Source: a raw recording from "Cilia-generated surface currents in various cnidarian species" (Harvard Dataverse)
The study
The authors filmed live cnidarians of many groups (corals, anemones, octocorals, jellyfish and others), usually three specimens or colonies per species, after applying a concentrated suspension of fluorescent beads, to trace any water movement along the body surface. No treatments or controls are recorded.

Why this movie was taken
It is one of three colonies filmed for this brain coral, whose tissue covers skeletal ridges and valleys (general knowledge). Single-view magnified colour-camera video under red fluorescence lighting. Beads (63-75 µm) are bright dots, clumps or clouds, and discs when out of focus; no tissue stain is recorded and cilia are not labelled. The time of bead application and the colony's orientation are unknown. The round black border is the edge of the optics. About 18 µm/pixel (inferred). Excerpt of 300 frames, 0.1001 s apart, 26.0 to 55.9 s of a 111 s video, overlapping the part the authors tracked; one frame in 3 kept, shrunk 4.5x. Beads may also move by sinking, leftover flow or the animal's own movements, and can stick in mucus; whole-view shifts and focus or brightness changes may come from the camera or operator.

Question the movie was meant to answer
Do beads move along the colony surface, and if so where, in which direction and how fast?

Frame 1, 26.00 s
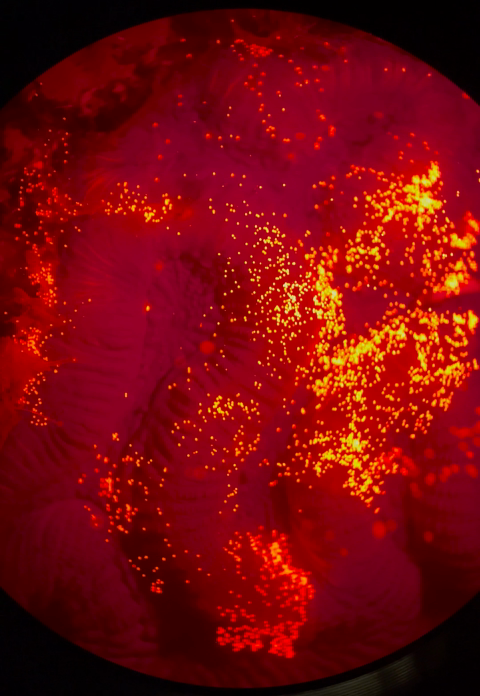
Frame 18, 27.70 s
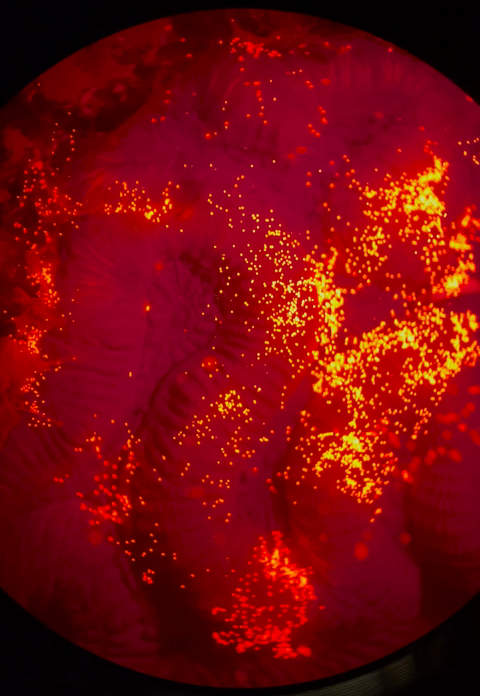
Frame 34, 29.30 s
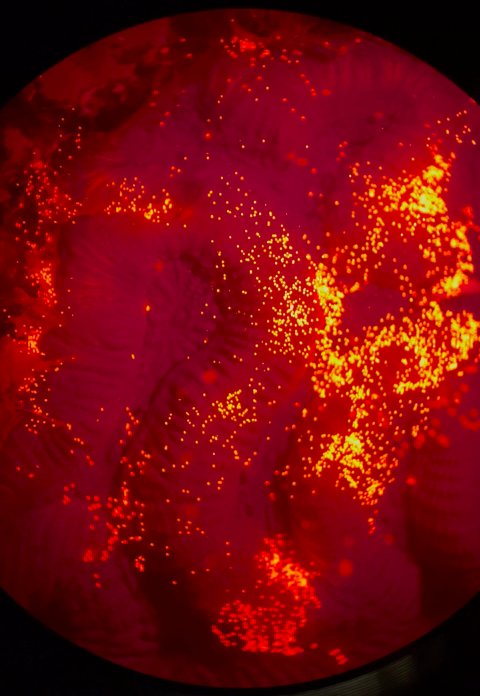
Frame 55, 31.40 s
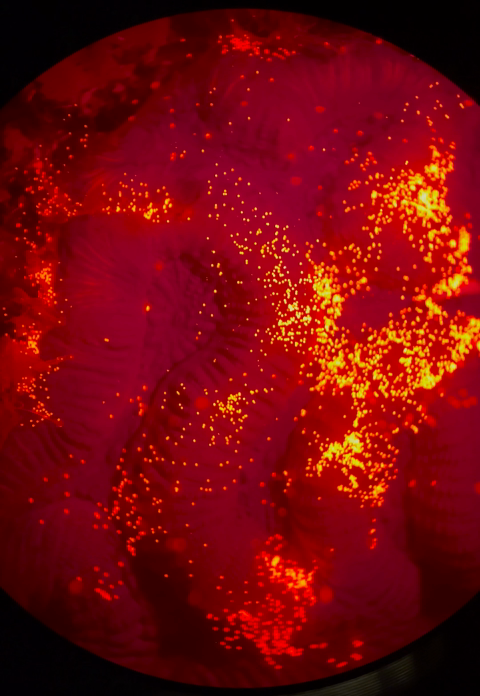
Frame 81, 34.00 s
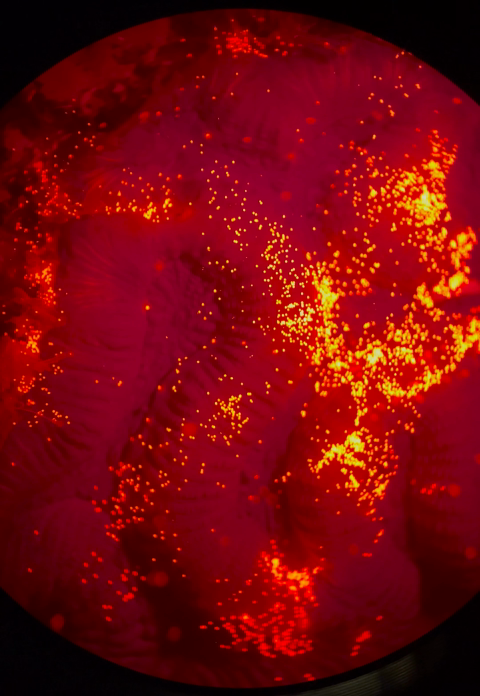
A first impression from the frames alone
Two opposed circulations seen face-on, which passive flow over relief would not easily make. Seen: beads circle a fixed spot in the accumulation at about 0.13 mm/s throughout, and a second loop about 1 mm across turns the other way, clearest around 31-41 s. Established: at about 0.3 mm/s and 1 mm in seawater the Reynolds number is below 1. An overlying stream then makes eddies mainly inside steep cavities, rolling about an axis along the cavity. Inference: loops turning in the plane of the surface, at least one on a slope outside the deep hollow, are more easily made by tissue patches pushing in different directions. The notes rejected an undriven eddy but did not use this geometric argument. The scale is inferred and bead height is unknown, so a tilted roll seen obliquely remains possible.

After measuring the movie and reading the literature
Two opposite millimetre-wide whirls over a brain coral
In one of three brain coral colonies filmed, beads trace two roughly one-millimetre circuits turning in opposite directions, one lasting the whole half-minute and one fading; whether cilia drive them, and whether they lie flat along the tissue or are rolls seen at an angle, was not tested.

The tests that would settle the cause, cilia arrest and bead height, cannot be run on this dataset, and the focus proxy that could be run is mixed to adverse. What can be said is what the beads do.

Over colony #3 beads do not simply stream along the ridges. Tracking recovers a clockwise circuit near (402,365) px whose mean azimuthal speed stays at 0.12-0.14 mm/s in 6 of 6 five-second windows, and a counterclockwise one of about 0.8 x 1.2 mm near (108,562) px that falls from 0.20 mm/s to nothing by about 46 s. Of 119 long tracks in the ring 18 turned more than half a circle, all clockwise; of 56 in the left loop 6 did, all counterclockwise; none completed a lap. Shuffled velocities give coherent turning at no more than 0.1% of centres, and the tissue is still. The first reader's observation stands, with corrections: the ring is fast below and left but nearly stalled along parts of its upper arc, where beads clump; the left loop peaks earlier than stated; other turning centres exist.

The geometric argument is only partly supported. The ring shows little overlap of opposed tracks, 1-4 cells of 22-34 per window, fewer than a comparison bundle in colony #1. Defocused discs, perhaps overlying water, drift on average about 110 degrees from the sharp beads. But in both other colonies discs and sharp beads agree on average, ring beads blur on the upper arc, and the left loop's opposed tracks overlap in 4 of 21, then 7 of 20 cells while it turns. A view-plane circuit need not be a tissue-plane one: a roll on a sloping wall would look similar. The projection therefore could have produced the face-on appearance, though averaging could not have produced the turning.

Cilia remain the likeliest driver (about 65% for the ring, 55% for the left loop), by analogy: in Porites lutea vortices appear only while cilia beat, and black corals show adjacent counter-rotating ones. In-plane swirls of both senses are known in airway cultures. The source paper mentions twisting currents in Diploria, citing Bouderlique et al. 2022, which I could not open and which may already map such loops.

No matching pair appears in either of the two other colonies (0 of 2), only weaker hits. This is real motion in one colony and probably a new case of a known kind. Stereo or side imaging with reversible cilia arrest would decide.

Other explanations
(1) Ciliary rolls standing off a sloping wall, seen obliquely: about 30% for the ring, 40% for the left loop. For: published coral vortices are of this kind; focus differences in both circuits; left-loop overlap. Against: low overlap in the ring; individual left-loop beads stay about equally blurred (mostly 2.2-2.9 px) round the turn, and the lower left of the view is blurrier anyway.
(2) Passive eddy made by an upper stream over relief: about 20% ring, 25% left loop. For: moving discs up to about 0.4 mm/s; disc and surface directions agree in the two other colonies; the left loop's downward leg runs with the discs. Against: directions differ on average in colony #3. Disc height is inferred.
(3) Leftover application or other bath motion: about 10% ring, 15% left loop. For: decay of the left loop (bead loss is another reason). Against: ring does not decay; Methods say imaging began once water had settled. At this scale inertia alone dies in about a second (established), so a continuing drive is needed.
(4) Other, e.g. rotating mucus raft: about 5% each. Against a raft: non-rigid profile, static upper clump. Mucus or settling as a contributor to clumping is not excluded.
(5) Tracking or camera artefact: under 2% for the existence of the circuits.

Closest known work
Nearest opened: PMC7200650 (passages read), Porites lutea: vortices of 200-500 um near living tissue, absent with cilia arrested. Same: coral near-surface vortices at comparable speed and scale. Differs: light-sheet view of the boundary layer above the tissue, smaller, with a cilia control.
PMC13319206 (passages read), black corals: ciliary vortices shaped by topography, some adjacent counter-rotating pairs between polyps. Differs in taxon and view.
PMC5799192 (passages read), airway cultures: coexisting clockwise and counterclockwise in-plane swirls from circular order of cilia beats. Differs in tissue; often rigid there, not here.
PMC13111671 (passages read): source paper; twisting scleractinian currents, no such loops described in parts read.
NOT opened: Bouderlique et al. 2022, Curr Biol 32:2596 (not found in the open collection), cited for Diploria surface flow and FTLE maps, the likeliest place for prior loops; Shapiro et al. 2014 (PMC4169935, not available).
Left as new: only a face-on, quantified opposed pair in one colony of Diploria, subject to those unopened papers.

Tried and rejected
Winding of each track about its own centroid: 12 clockwise and 18 counterclockwise in colony #3, 20 and 20 in #1, 13 and 9 in #2; dominated by small wiggles, shows both signs everywhere, so replaced by sector-wise circulation with a shuffled null.
Width-based overlap: too few isolated beads in the ring; repeated without width. The ring is lower than the comparison region in every window, only modestly in the first and last; the left loop is not lower.
Width by sector: ring 1.69 px at bottom, about 2.1-2.2 at top, where beads are few and clumped; left loop at 26-31 s 1.73-1.85 on the up-left leg, 2.35-2.44 on the returning leg with only 9 samples. Both differences speak against a level circuit but are confounded by crowding and by a blurrier lower-left field.
Ring extent from tracks (0.95 x 0.6 mm) is biased by partial circuits; not used as aspect. Blue-channel registration is unusable in colony #2. OpenCV absent.
PROCESSING: time averaging alone cannot make the circuits, since single beads turn 174-274 degrees. Projection could make a tilted roll look like a face-on loop; this is not excluded. The excerpt covers 30 of 111 s, so onset and later fate are unknown. One frame in 3 and 4.5x shrinking are adequate for separate beads (0.3 mm/s is about 1.7 px per frame, link limits 2-3 px), but bead identity is unsafe in the clump, where slow speeds may be underestimated. Speeds rest on an inferred scale.

